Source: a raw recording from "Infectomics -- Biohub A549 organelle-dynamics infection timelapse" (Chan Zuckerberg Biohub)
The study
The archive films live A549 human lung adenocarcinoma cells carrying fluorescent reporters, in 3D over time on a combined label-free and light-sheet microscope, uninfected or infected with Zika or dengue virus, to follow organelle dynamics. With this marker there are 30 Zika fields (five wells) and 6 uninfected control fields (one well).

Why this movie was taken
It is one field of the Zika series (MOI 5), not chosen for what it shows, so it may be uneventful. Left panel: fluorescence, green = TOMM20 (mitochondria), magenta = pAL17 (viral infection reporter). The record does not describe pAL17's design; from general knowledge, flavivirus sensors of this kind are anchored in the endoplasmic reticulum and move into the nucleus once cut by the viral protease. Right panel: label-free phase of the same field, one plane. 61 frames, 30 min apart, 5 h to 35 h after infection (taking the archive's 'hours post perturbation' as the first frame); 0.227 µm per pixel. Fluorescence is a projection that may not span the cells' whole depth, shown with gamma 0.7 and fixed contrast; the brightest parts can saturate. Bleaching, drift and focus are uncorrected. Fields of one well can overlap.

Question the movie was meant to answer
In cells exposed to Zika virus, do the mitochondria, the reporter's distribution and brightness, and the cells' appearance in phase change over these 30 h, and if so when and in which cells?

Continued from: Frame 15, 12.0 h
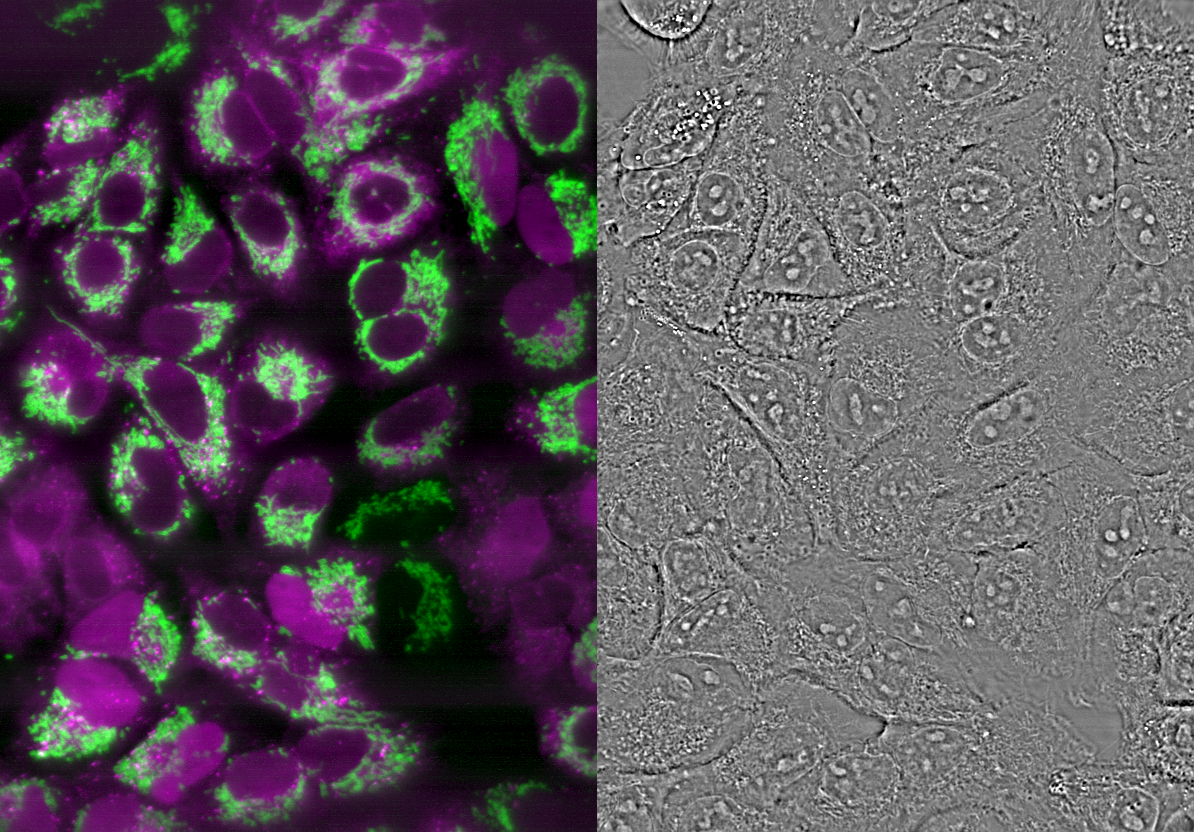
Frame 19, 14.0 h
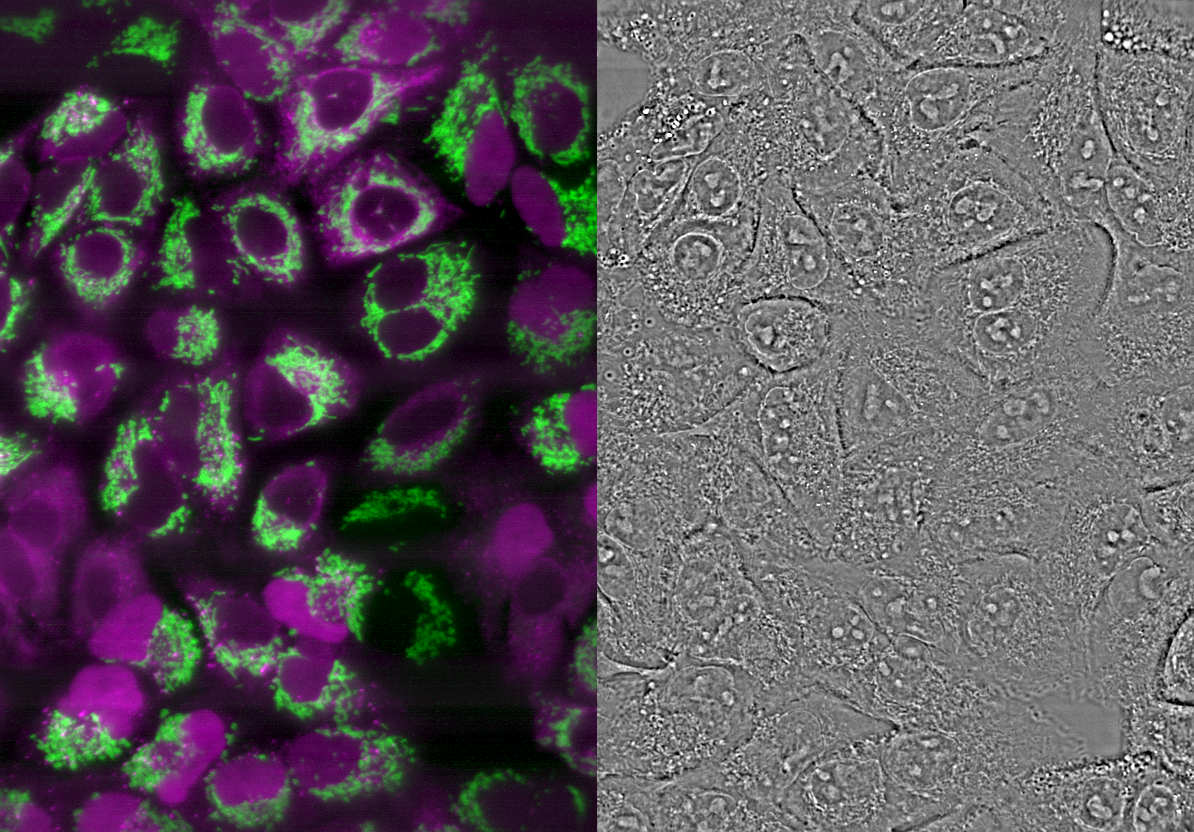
The nuclear shift of pAL17 has lasted, as protease cleavage would predict. In the lower cluster, several nuclei stay brighter than their cytoplasm through 14.0 h, two of them brightening further, and the large TOMM20-poor cell's nucleus becomes more distinct. Two hours of persistence makes a passing focus change less likely, and Zika NS2B-NS3 activity a stronger candidate, though unequal expression still matters. These cells keep thread-like mitochondria gathered beside the nucleus, without general fragmentation.

Most upper cells still have dim nuclei. One keeps strong cytoplasmic reporter around a darker nucleus crossed by a bright, branched fold, probably an envelope invagination carrying ER membrane; this fits largely uncut reporter.

A central cell contracts gradually and by 14.0 h is raised with a sharp phase border, its mitochondria compacted beside a smaller-looking nucleus. It may be preparing for mitosis or retracting. Its neighbour has withdrawn its long process; its mitochondria covered the nucleus around 13.0–13.5 h, then moved to one side, showing that motility persists.

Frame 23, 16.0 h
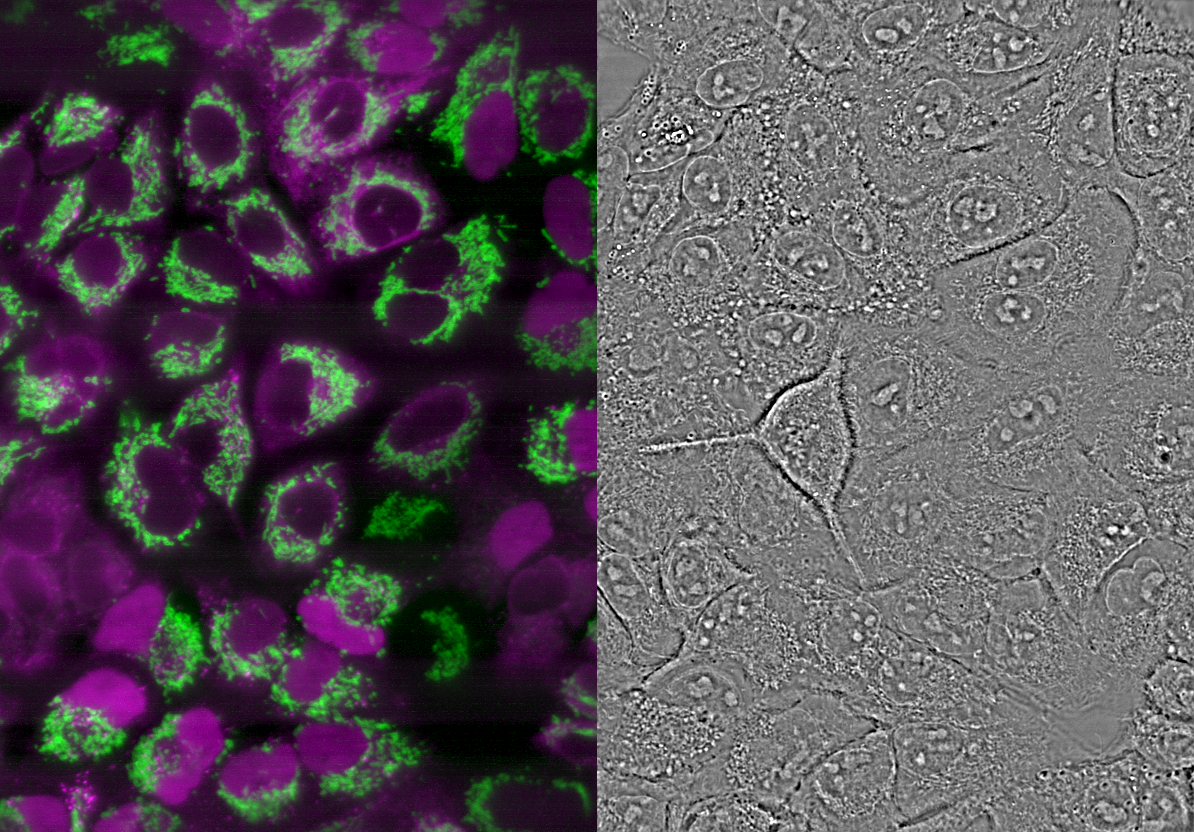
The central cell was retracting, with no sign of mitosis. It lowered by 14.5 h, rose again at 15.0 h, and by 16.0 h had respread with one nucleus, its mitochondria fanned along one side. The neighbour just below now contracts more sharply: flat until about 15.0 h, it becomes a raised, refractile, star-shaped cell by 16.0 h, held by long tethers. Such rapid contraction from flat resembles the start of mitotic rounding in earlier cells here, with persistent adhesions probably keeping it from becoming round; its mitochondria compress into a crescent but stay thread-like. Another transient retraction, or virus-induced weakening of adhesion, remains possible, and reporter marks neither cell's nucleus strongly.

In the lower cluster, nuclear pAL17 stays high, and two moderately bright nuclei gain further, consistent with continued cleavage by Zika protease. Most upper nuclei remain dim, and the folded nucleus still sits within bright cytoplasmic reporter.

Some mitochondria in one central cell look short or ring-shaped, but nearby networks remain threaded, so this is not yet general fragmentation.

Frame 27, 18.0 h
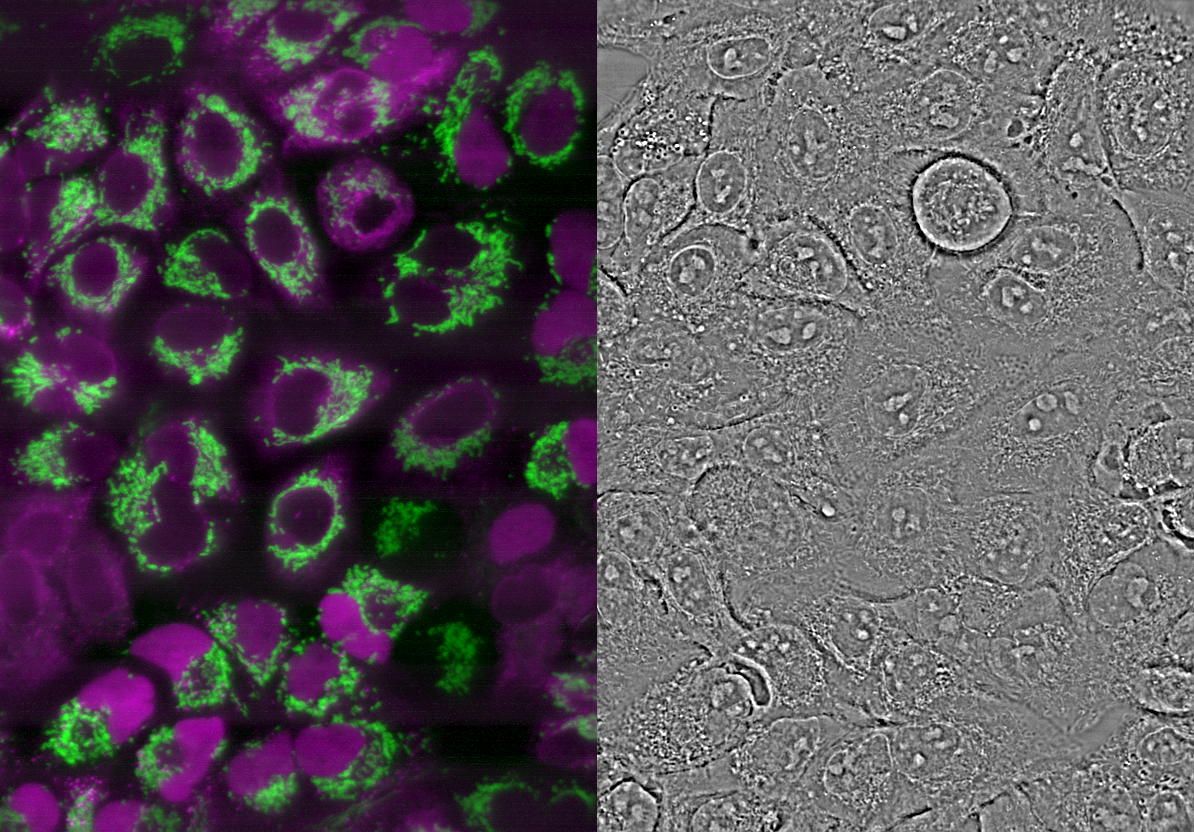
The star-shaped central cell was entering mitosis. By 16.5 h it has pinched into two bodies joined by a thin bridge. Both daughters have flattened by 18.0 h, their mitochondria clustered on opposite outer sides and dim nuclei facing inward, as in earlier daughters. Long adhesive tethers probably kept the mother from looking round.

A second mitosis is starting in an upper cell with strong cytoplasmic pAL17: still flat at 17.5 h, it is a sphere at 18.0 h. Reporter surrounds a dark, ring-like zone with a brighter centre, probably condensed chromosomes seen end-on. Its earlier darker nucleus suggests largely uncut reporter, though it could still be infected.

In the lower cluster the brightest nuclei hold a plateau while one or two others still gain slightly, so the putative protease signal persists but does not visibly spread upward. Mitochondria there remain largely threaded. A first crescent-shaped gap opens beside one of these cells by 18.0 h, a sign of retraction, and edge cells look raised and refractile, their fate unclear.

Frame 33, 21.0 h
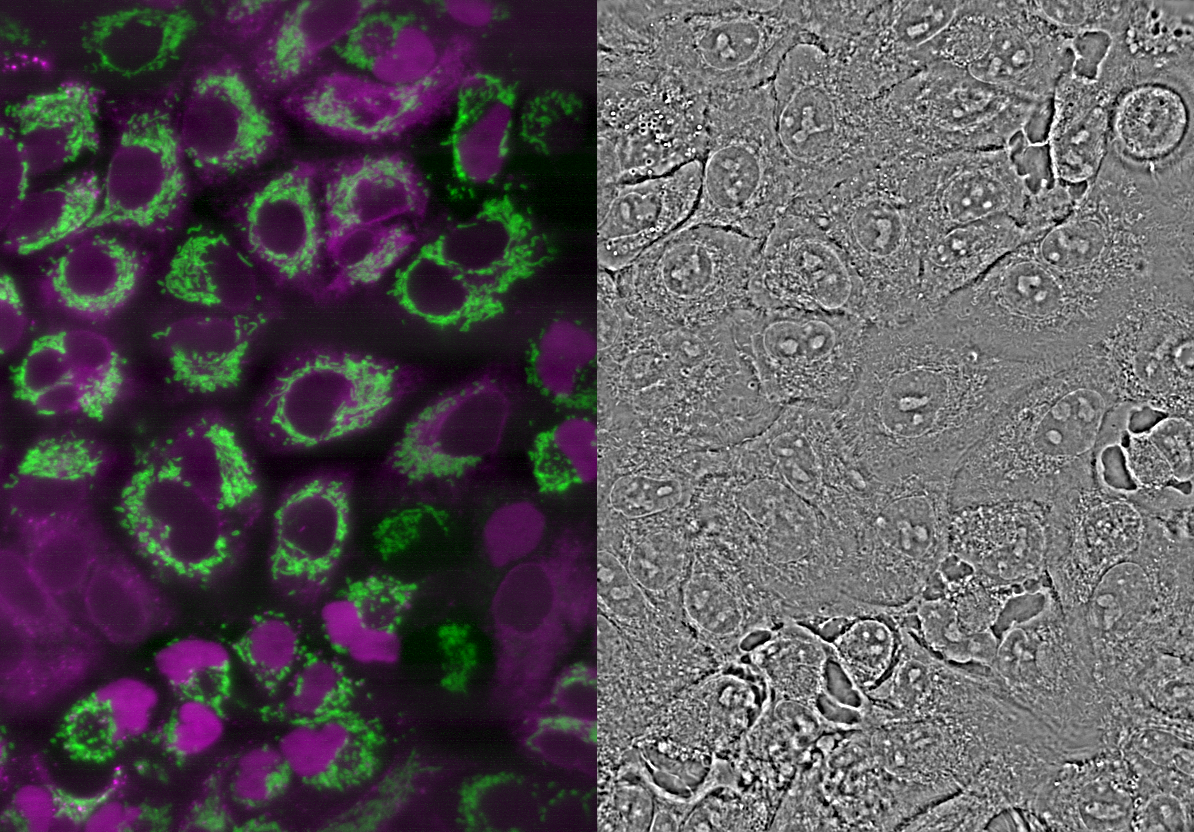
Reporter-positive cells are losing their attachments, the first sustained cell damage here that tracks pAL17. Gaps with refractile borders around the lower cluster, already open by 18.5 h, widen to 21.0 h, while several bright nuclei become smaller or indented and one or two moderate ones brighten. By 20.0 h some of these nuclei sit beside a round cytoplasmic zone that mitochondria encircle. Similar gaps surround cells with nuclear reporter at the upper and side edges from 18.0–18.5 h. This fits contraction and weakening adhesion in cells with active Zika protease, probably a cytopathic response, though transgene stress is possible. Mitochondria in retracting cells look sparser and more punctate, perhaps fragmenting, but cell thickening could hide part of the network.

Most dim-nucleus cells in the upper sheet stay spread, with threaded mitochondria. The upper mitotic cell had divided by 18.5 h; both daughters flattened and kept cytoplasmic pAL17 around darker nuclei, consistent with mostly uncut reporter. Another reporter-dim cell, still flat at 20.0 h, is a sphere from 20.5 h, probably in mitosis.

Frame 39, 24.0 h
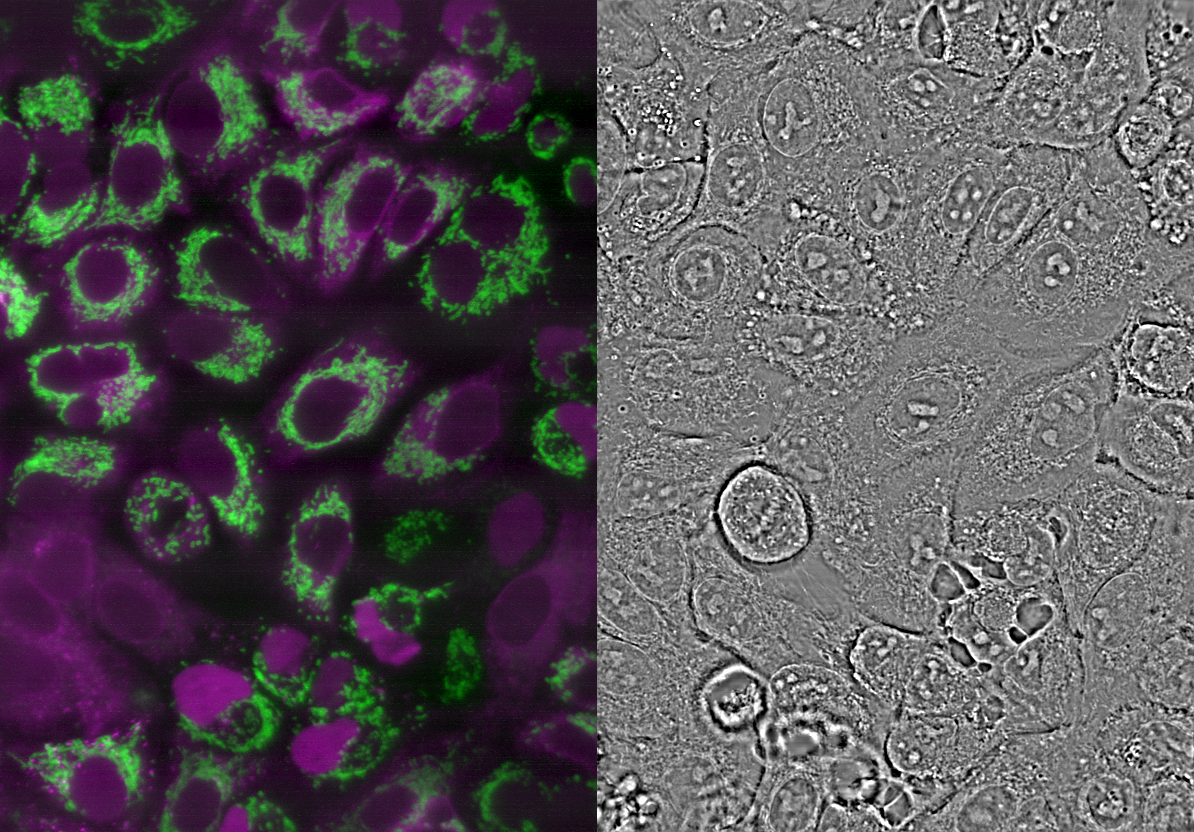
Three reporter-bright cells in the lower cluster have died, two of them strong reporters, the first such loss here. Between 21.0 and 21.5 h, their nuclear reporter and mitochondrial networks vanished, leaving a small reporter-bearing remnant that fades by 22.5 h, while phase shows blebs and then refractile debris. Rapid blebbing suggests apoptosis followed by membrane rupture; Zika cytopathic death is likely but unproven.

Surviving bright neighbours keep indented or cap-like nuclei beside the round zone that TOMM20 mitochondria encircle. In other Zika-infected A549 cells, replication vesicles cluster on one side of the nucleus (PMC13288479), so this may be a viral factory. Their mitochondria are shorter in places but not uniformly fragmented.

Retraction is not always terminal: cells at the side edge have partly respread by 24.0 h. Dimmer cells still divide. An upper cell with cytoplasmic pAL17 rounded at 22.0 h and became two by 22.5 h, and a central cell rounded at 24.0 h with scattered TOMM20 fragments. The 20.5 h sphere stayed round until 22.0 h, longer than earlier mitoses here, and gave two small bodies that remain rounded and granular, so its division was probably delayed or faulty.

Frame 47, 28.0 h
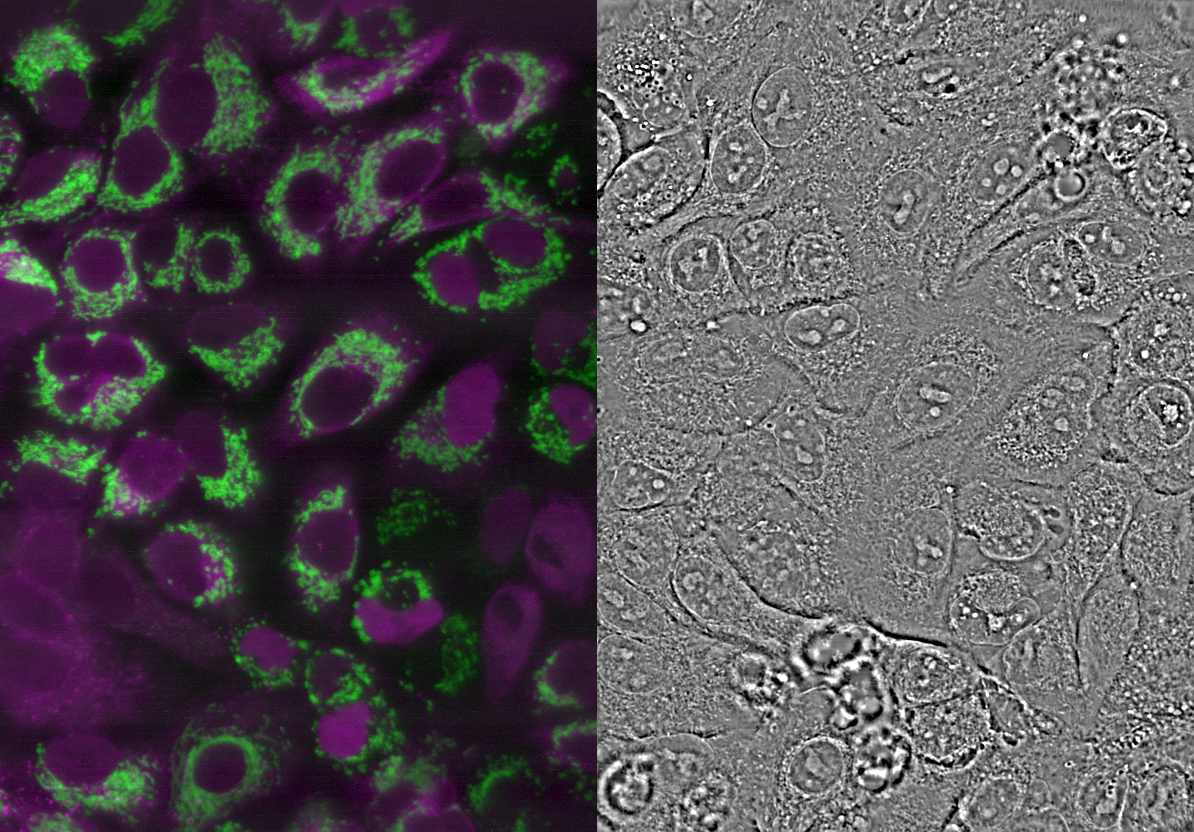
Nuclear pAL17 is now appearing in cells that had been dim, so Zika protease activity is probably spreading or emerging later beyond the lower cluster. A right-central cell starts first, its nucleus roughly doubling from about 25 to 28 h without division. The central mitotic cell had divided by 24.5 h, and its daughters' nuclei brighten mainly from about 27.5 h. That delay argues against simple reporter trapping as the nuclear envelope re-formed. In one daughter the mitochondria are short rods and dots from 27.0 h, while dim neighbours stay threaded. Of two abutting nuclei above the right-central cell, one is brighter and has a granular indented zone beside it in phase, possibly a replication compartment.

Death takes two more reporter-positive cells between 26.0 and 26.5 h. The brightest lower nucleus disappears with its mitochondria amid refractile debris, and an upper-edge cell with moderate nuclear reporter, retracted since about 18.5 h, loses its nucleus and blebs apart. Loss within 30 minutes after hours of nuclear signal fits late cytopathic lysis, though apoptosis may precede it.

Other cells still cycle. A reporter-dim upper cell contracted, rounded by 26.5 h and became two by 27.5 h. A TOMM20-poor cell, raised at 27.5 h with reporter excluded from its centre, is two cells by 28.0 h.

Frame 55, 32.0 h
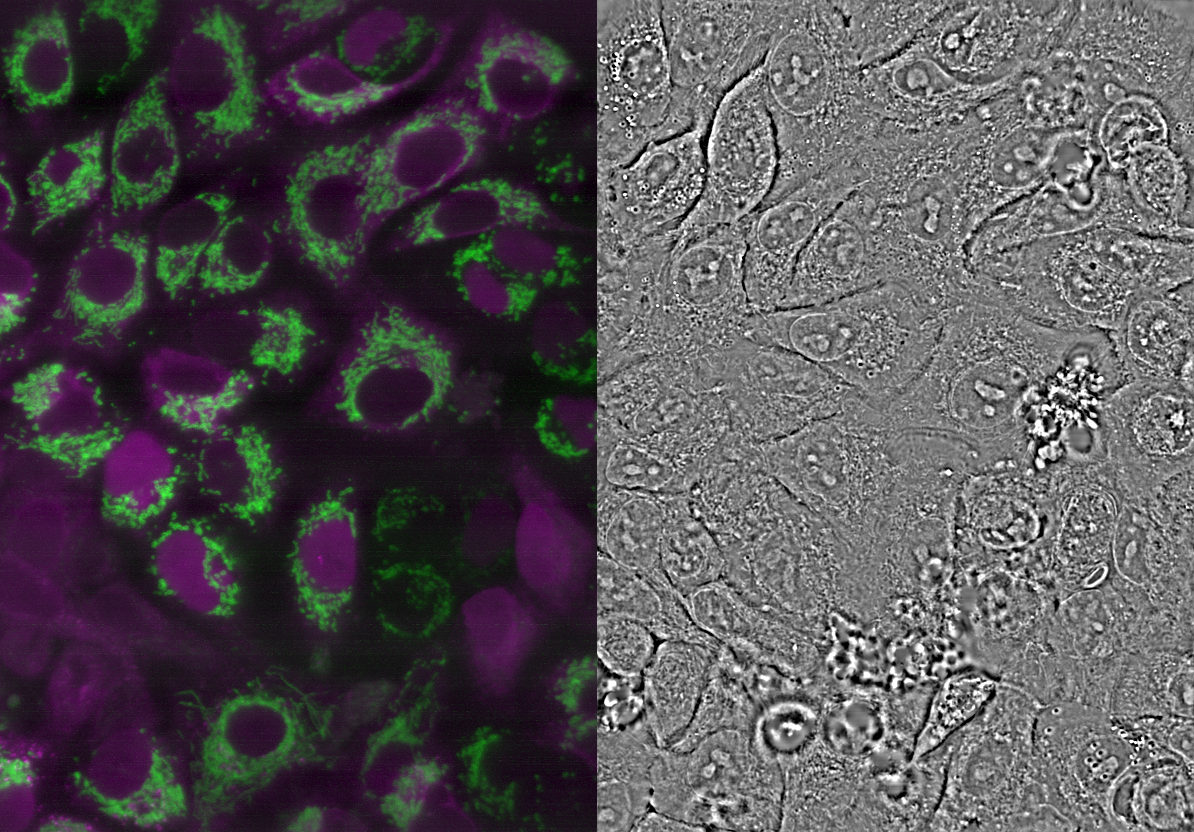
Cells that turned on nuclear pAL17 are now dying. The right-central cell, whose nucleus brightened without division by 28.0 h, still has nucleus and mitochondria at 31.0 h; by 31.5 h both are lost and a cluster of blebs stands in their place, collapsing to debris by 32.0 h. Its sensor signal thus preceded death by about six hours. In the lower cluster, cells are lost one after another: one by 29.0 h, a second by 29.5 h, the cell with the cap-like nucleus between 29.5 and 30.0 h and the last bright one by 31.0 h. Blebbing suggests apoptosis, then lysis, probably Zika-driven.

Meanwhile three left-central nuclei brighten steadily, one strongly, consistent with accumulating protease product; two of them are daughters of the 24.0 h mitosis. They keep mitochondria, partly short pieces, in crescents. One of the abutting nuclei is now smaller, compressed beside a granular zone, fitting a growing replication compartment.

Division continues: the cleft-nucleus cell rounds at 30.0 h with TOMM20 fragments, splits by 30.5 h and its daughters flatten by 31.5 h. A TOMM20-poor cell is in cytokinesis at 30.5 h.

